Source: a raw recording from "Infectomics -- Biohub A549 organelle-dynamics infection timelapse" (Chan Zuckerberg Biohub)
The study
Live A549 human lung adenocarcinoma cells carrying fluorescent reporters are imaged over time on Mantis, a correlative label-free and light-sheet microscope, with or without virus. For this marker the archive holds 16 fields with Zika virus at MOI 5 (well B4) and 4 uninfected fields (well A4).

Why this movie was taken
It is one field of the Zika virus set, not chosen for what it shows. Left panel, fluorescence: green is G3BP1, a cytosolic protein that gathers in stress granules; magenta is pAL17, a viral infection reporter. From general knowledge, not the record, flavivirus sensors of this kind are anchored in the endoplasmic reticulum and move into the nucleus when cut by the viral protease. Right panel: label-free phase, same field, one plane. 67 frames, 30 min apart, 3 to 36 h after infection (taking the archive's time as the first frame); 0.227 µm per pixel. Fluorescence is a projection that may not span the whole cell depth, reduced in size, at gamma 0.7 and fixed contrast; bright parts can saturate. Bleaching, drift and focus are uncorrected. Fields of one well may overlap.

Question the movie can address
Do the distribution and brightness of G3BP1 and the reporter, and the shape of the cells, change over time with virus, and if so, when and in which cells?

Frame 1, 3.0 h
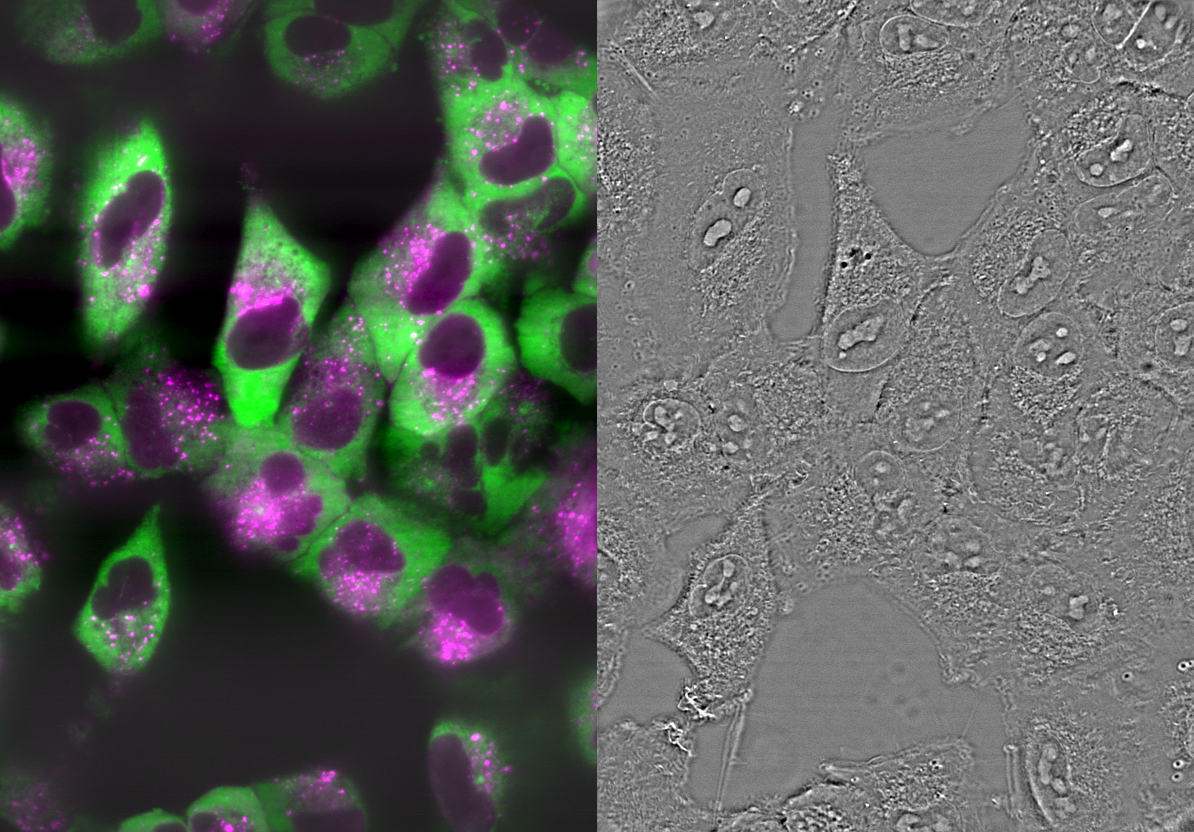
These A549 lung carcinoma cells are about three hours into exposure to Zika virus, and none yet shows an obvious response. Zika enters by endocytosis and translates its RNA into one polyprotein at the ER, where host proteases and the viral NS2B-NS3 protease cut it. The pAL17 reporter, if it is the usual ER-anchored type, would move into the nucleus once that protease builds up. G3BP1 reports a second arm: when stress stalls translation, it condenses with untranslated mRNA into stress granules, which Zika is known from other work to restrain.

At present G3BP1 fills the cytosol smoothly and stays out of the nuclei, with no clear granules, so translation is probably not broadly stalled. Its level differs widely between neighbours, as expected from uneven reporter expression or cell thickness. pAL17 sits mostly in perinuclear puncta, perhaps reporter accumulated in endolysosomes or ER-derived clusters, with only a dim nuclear haze. That haze varies between cells and is the baseline for judging later entry; it cannot yet be read as infection. Phase shows flat, adherent cells with intact nuclear outlines and prominent nucleoli, leaving some bare substrate. Several nuclei are lobed or fragmented-looking, an irregularity common in this cancer line.

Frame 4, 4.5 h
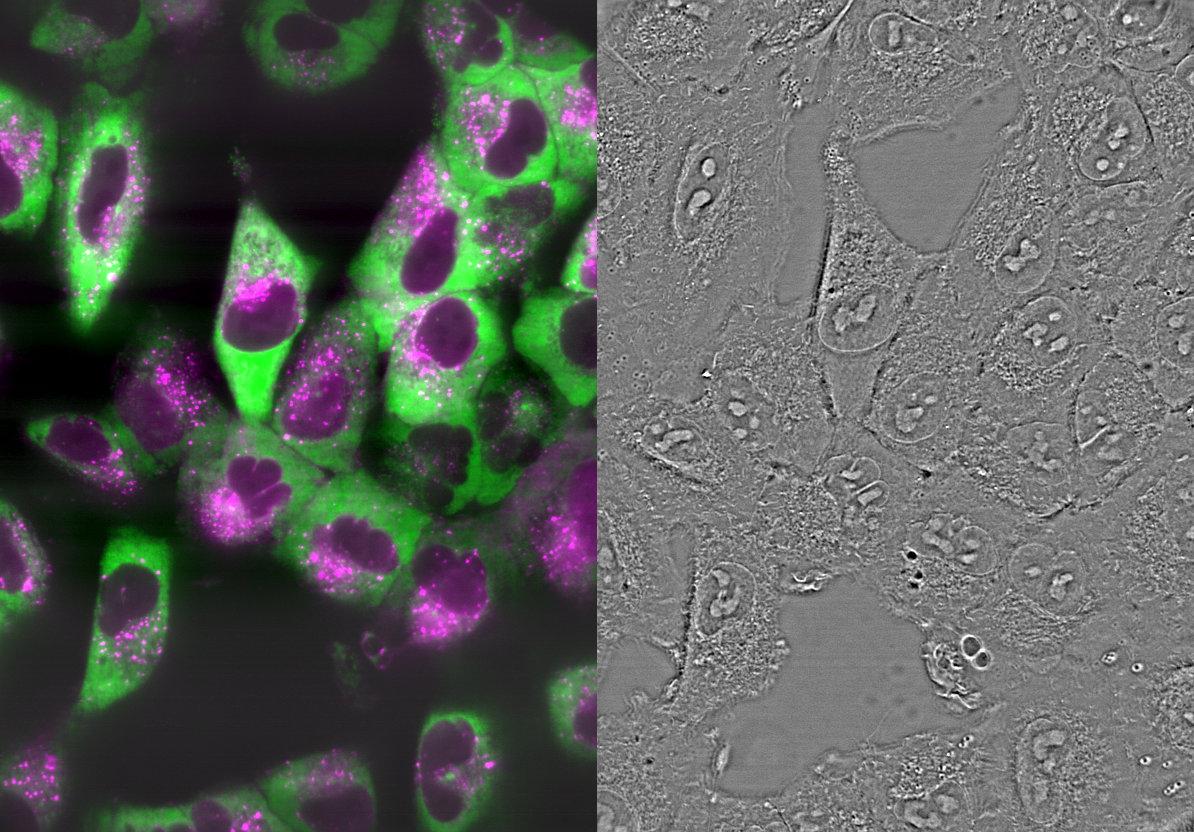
The cells are still crawling and rearranging, with no sign yet that infection has switched on either readout. The clearest change is in the isolated cell beside the lower gap, which goes from a tapered diamond to a broader, blunt column, with most of the reshaping done by 4.0 h. This is ordinary actin-driven spreading, not the rounding of a dying cell. A nearby cell's lobed nucleus folds its lobes closer together, probably as cytoskeletal forces deform it.

pAL17 puncta reshuffle around the nuclei, as moving organelles would, but the nuclear haze does not rise steadily in any cell. Protease activity is therefore undetected, which is plausible at 4.5 h because newly entered genomes must first be translated and amplified. G3BP1 remains diffuse and cytosolic. Its mesh-like voids in the spindle-shaped cell probably mark organelles that exclude it, and the pale dots mostly coincide with reporter puncta, so they are not convincing stress granules.

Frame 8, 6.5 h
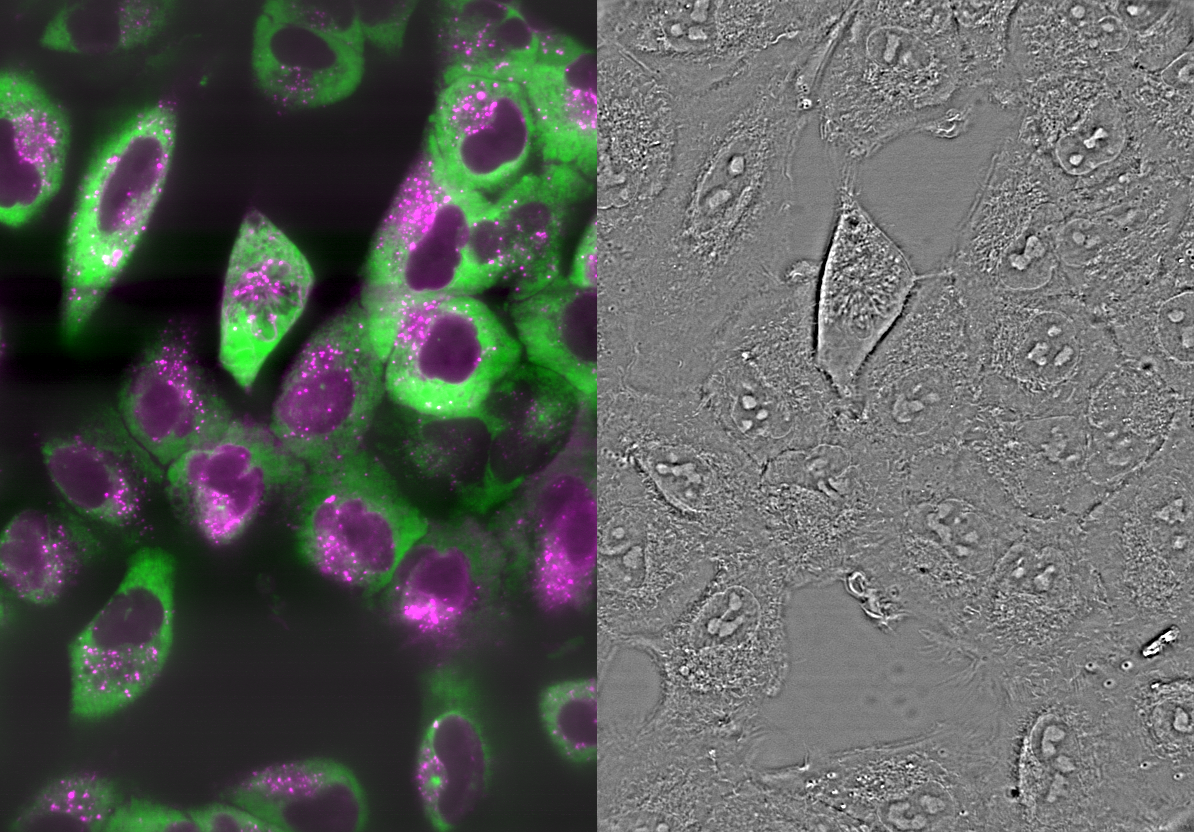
The spindle-shaped cell has probably entered mitosis, while its neighbours still show no infection response. Between 4.5 and 6.0 h its nucleus rounds up and the pAL17 puncta capping it spread out. By 6.5 h, within one 30 min interval, the nuclear outline and nucleoli are gone, G3BP1 fills the former nuclear area, and the cell has shortened and pulled in its lower tail. The nuclear envelope has evidently broken down, letting cytosol in. The radial, G3BP1-poor fingers are probably condensed chromosomes in a prometaphase-like rosette, matched by radial texture in phase, and the puncta gathered at its centre may be organelles clustered near spindle poles. Early death is less likely, given the ordered pattern and absence of blebs, but only a later division would settle it.

Reporter in this area is therefore not evidence of protease cleavage. Elsewhere the nuclear haze shows no sustained rise, and G3BP1 stays diffuse without clear stress granules as cells keep crawling and reshaping.

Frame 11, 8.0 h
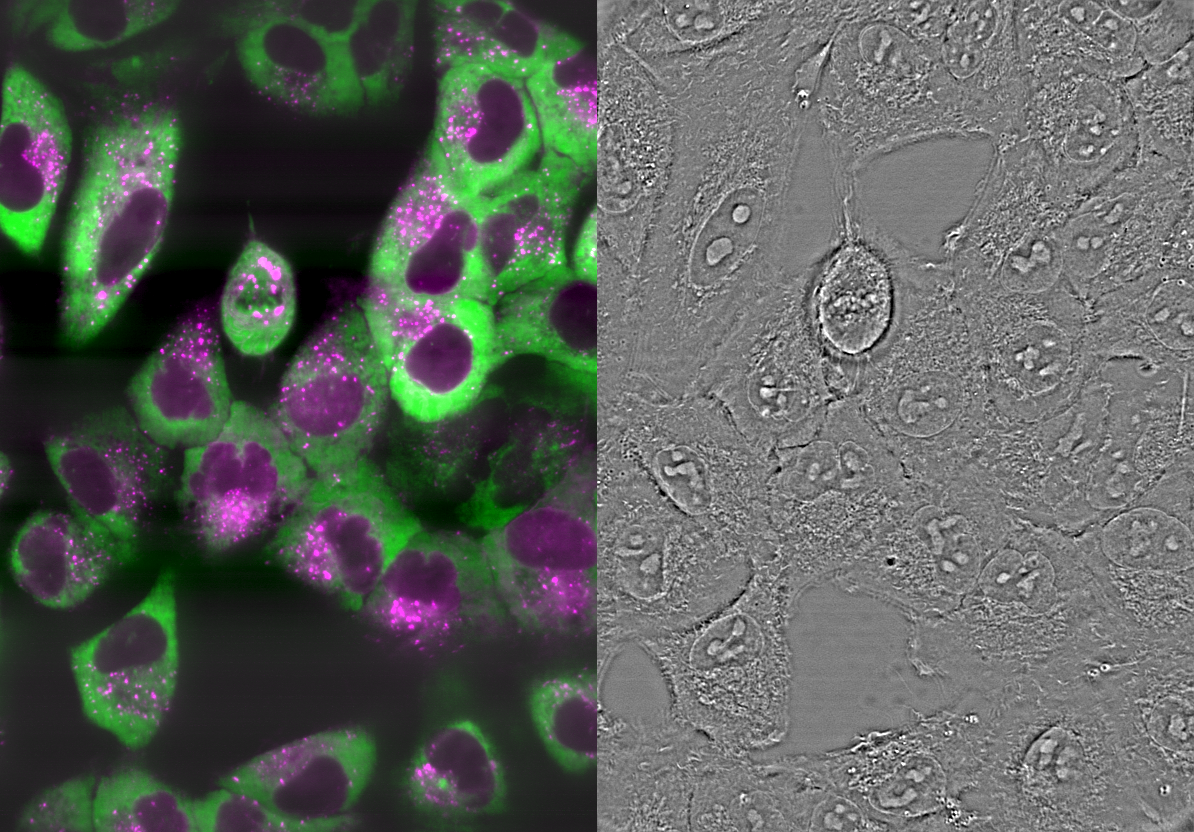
The spindle-shaped cell continues through mitosis but has not divided, which favours division over the early death considered earlier. By 7.0 h its pAL17 puncta have separated into two groups on opposite sides of the G3BP1-poor chromosome region, as expected if organelles collect around two spindle poles. That region then narrows into a patchy central zone, probably chromosomes congressing toward a plate. Meanwhile the cell steadily shortens to an oval, trailing a thin retraction fibre from its former tip; cortical actomyosin tension and osmotic swelling typically drive such rounding, making room for the spindle.

No chromosome separation or furrow is visible 1.5 h after envelope breakdown, longer than many cultured cells need. Unaligned chromosomes could be holding the spindle checkpoint, but light stress or infection cannot be excluded from one cell.

In the interphase neighbours, nuclear pAL17 shows no sustained rise, and G3BP1 remains diffuse; a few small bright dots fade or shift with reporter puncta. Neither readout yet reports infection or stalled translation.

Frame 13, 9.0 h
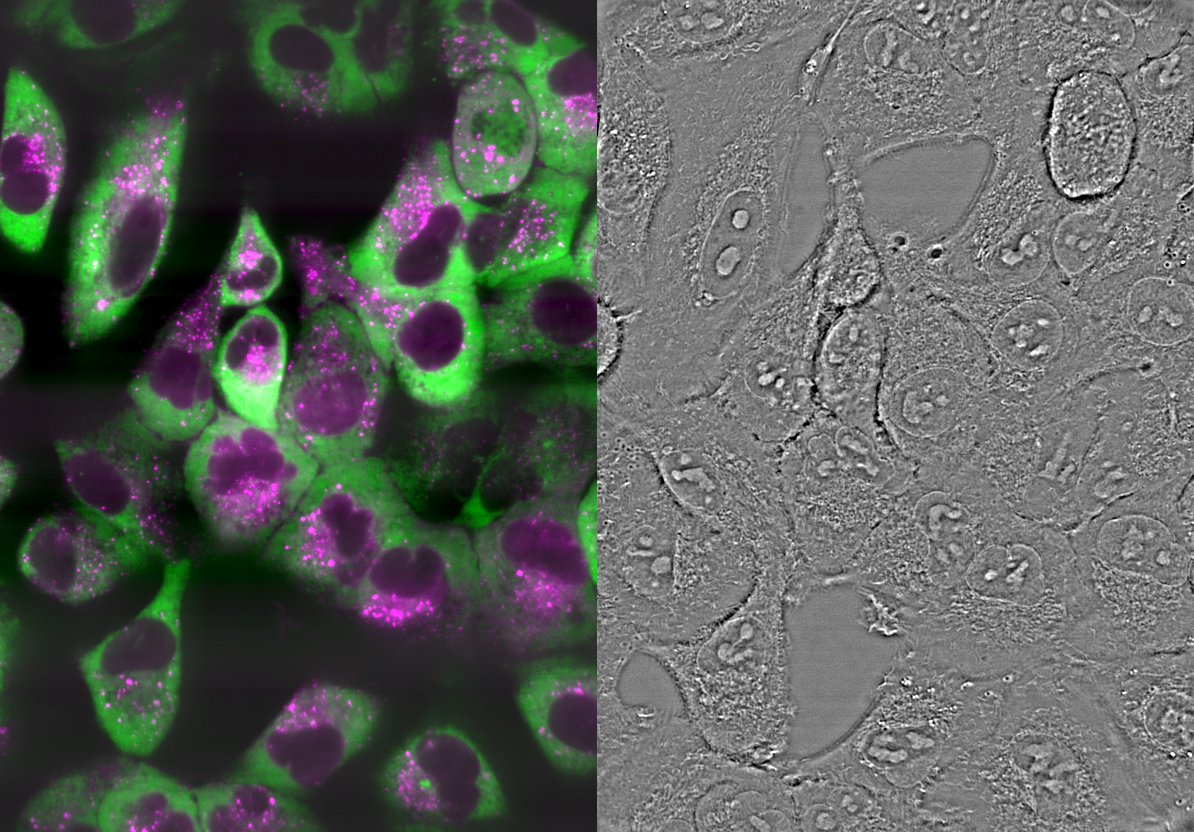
The spindle-shaped cell has divided, confirming mitosis and ruling out the early death considered before. By 8.5 h two rounded daughters remain joined by a thin bridge with a small G3BP1-containing swelling, so chromosome separation and furrowing fit within one 30 min interval, roughly 1.5 to 2.5 h after envelope breakdown. The long prometaphase therefore resolved into division. Their small G3BP1-free nuclei enlarge by 9.0 h as the daughters elongate and flatten, showing that nuclear envelopes have re-formed and adhesion is returning. pAL17 puncta collect beside each new nucleus, probably as inherited organelles regroup around the centrosome.

A second cell, in the crowded cluster across the gap, has now entered mitosis: its nucleus was intact at 8.5 h, but by 9.0 h the cell is a rounded oval with G3BP1 flooding the nuclear area around darker, probably chromosomal, patches. Its diffuse pAL17 probably reflects nuclear and cytosolic mixing, not cleavage. In interphase neighbours, nuclear pAL17 shows no clear rise and G3BP1 stays diffuse, so infection remains undetected while cells keep cycling.

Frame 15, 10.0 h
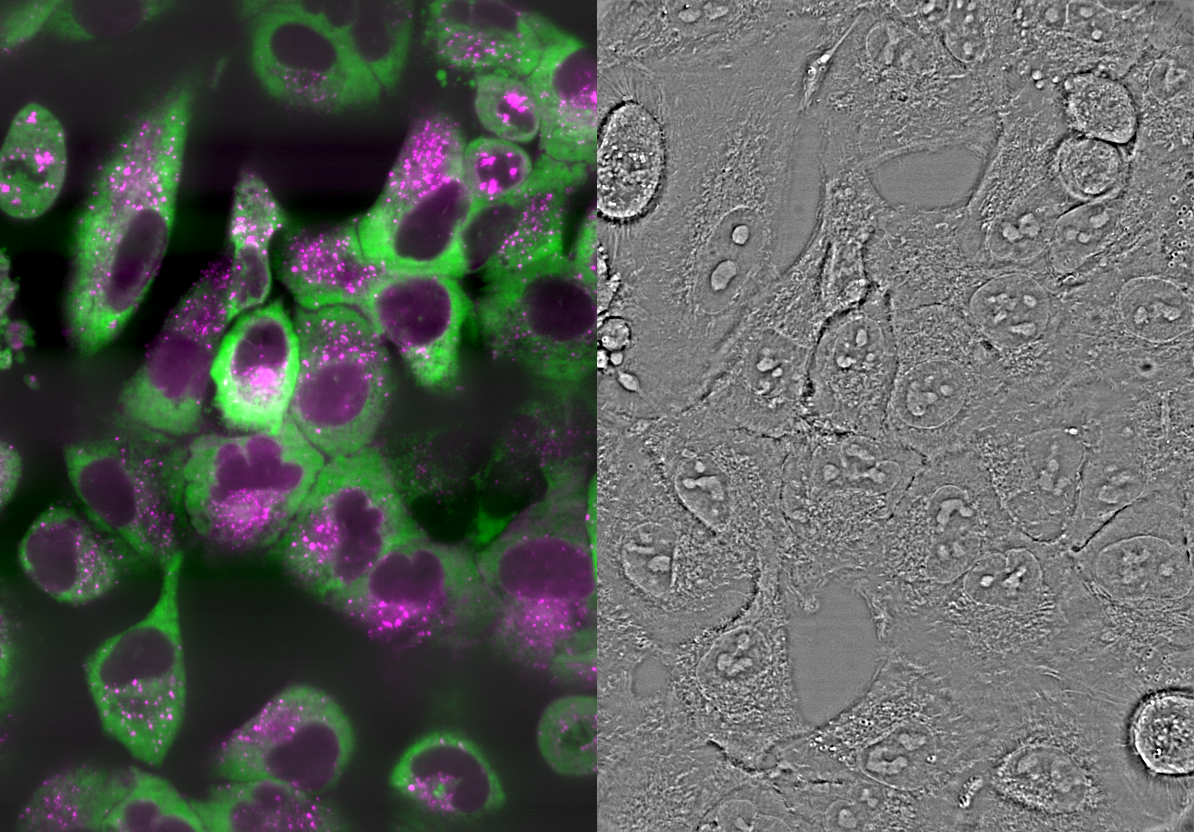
The population is still cycling, with several divisions under way at once. The second mitotic cell has divided: still a single rounded cell at 9.5 h, it is two small round daughters by 10.0 h, at most about 1.5 h after envelope breakdown and faster than the first division. G3BP1 is again excluded from their compact nuclei. Their bright pAL17 clumps overlie the nuclear areas, but are probably inherited organelles pressed around or over them, not cleaved reporter.

Two more cells round up between 9.5 and 10.0 h. The one with a two-lobed or double nucleus now has G3BP1 throughout, separated pAL17 groups and radiating retraction fibres, which fits mitotic entry; the other, at the opposite edge, probably does too.

Meanwhile, a cell at the field edge that had rounded by 9.0 h breaks into blebs at 10.0 h. This could be apoptosis, but a cell that has been round for an hour may also bleb vigorously as it divides, and part of it lies outside the field. The first daughters keep spreading, and interphase cells still show neither sustained nuclear pAL17 gain nor clear stress granules.

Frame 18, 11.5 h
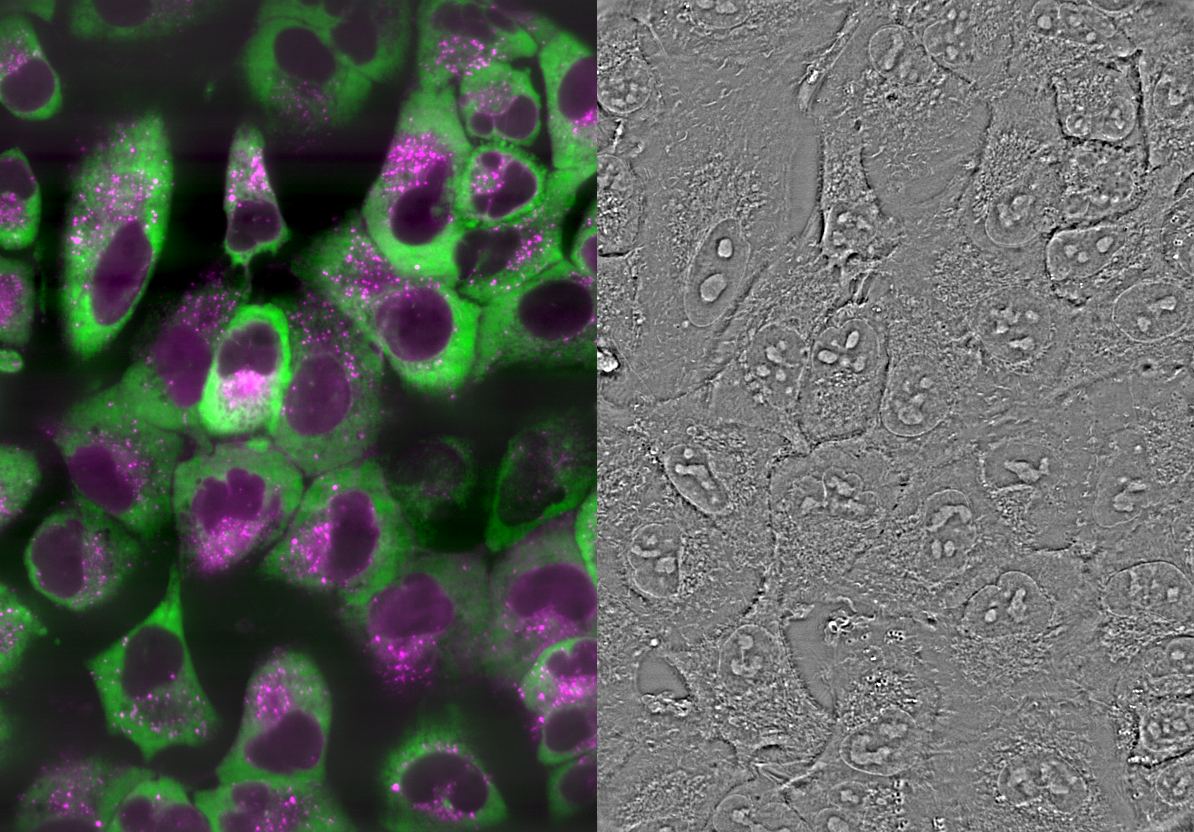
Both cells that had rounded up by 10.0 h have divided, confirming mitotic entry. By 10.5 h each is a pair of rounded daughters with G3BP1 again excluded from their nuclei, and by 11.5 h they are flattening against their neighbours. The second mitotic pair, in the crowded cluster, also re-spreads. pAL17 puncta there now lie mainly beside or between the nuclear lobes, which supports inherited organelles over cleaved reporter at 10.0 h. At least one of these daughters has a nucleus in rounded lobes or separate pieces, perhaps from chromosomes that segregated or re-enveloped unevenly; uninfected A549 fields show many such nuclei, so it need not reflect virus.

Neighbouring cells advance over bare substrate, closing the upper gap and narrowing the lower one. The small tapered cell, the upper daughter of the first division, draws in its lower end to a thin strand while its squeezed nucleus broadens, probably as compression between neighbours eases. Where the edge cell was blebbing, a flat adherent cell lies by 11.0 h beside one small refractile body. That favours re-spreading after a blebbing division over death, though a neighbour moving in is possible.

Nuclear pAL17 shows no clear rise above its earlier level in interphase cells, and G3BP1 remains diffuse, so neither infection readout has switched on at 11.5 h.

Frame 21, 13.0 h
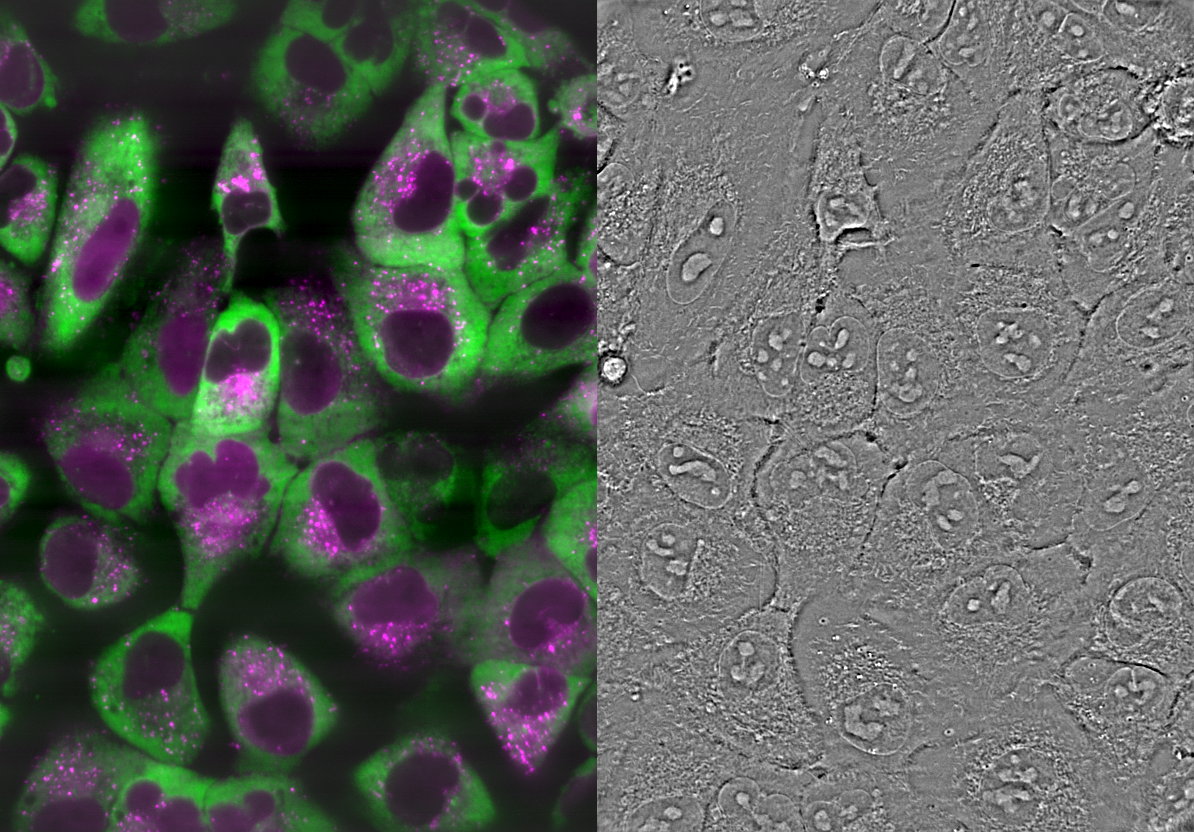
One cell may be giving the first sign of viral protease activity: the elongated cell bordering the upper gap gains nuclear pAL17 haze, clearest from 12.5 to 13.0 h, while most neighbouring nuclei do not brighten. Cleaved reporter entering the nucleus would explain this, and 13 h is plausible for accumulating NS2B-NS3. Its nucleus also narrows, however, so thickness or focus could contribute; the rise must persist to count.

In the crowded cluster, a recently divided daughter passes through a blebbed, ruffled stage at 12.0 h and then flattens. Its nucleus now appears as several rounded G3BP1-free bodies around central pAL17 puncta, fitting uneven segregation or envelope reassembly, although thin nuclear bridges could be missed and uninfected A549 cells often do the same. At the nearby field edge another cell enters mitosis: its nucleus is intact at 11.5 h, G3BP1 floods the nuclear area around a darker, probably chromosomal patch by 12.0 h, the cell is round at 12.5 h, and it is smaller and blebbing at 13.0 h, as expected near the end of division.

Spreading cells close the remaining lower gap. G3BP1 stays diffuse without convincing stress granules, including in the candidate infected cell.

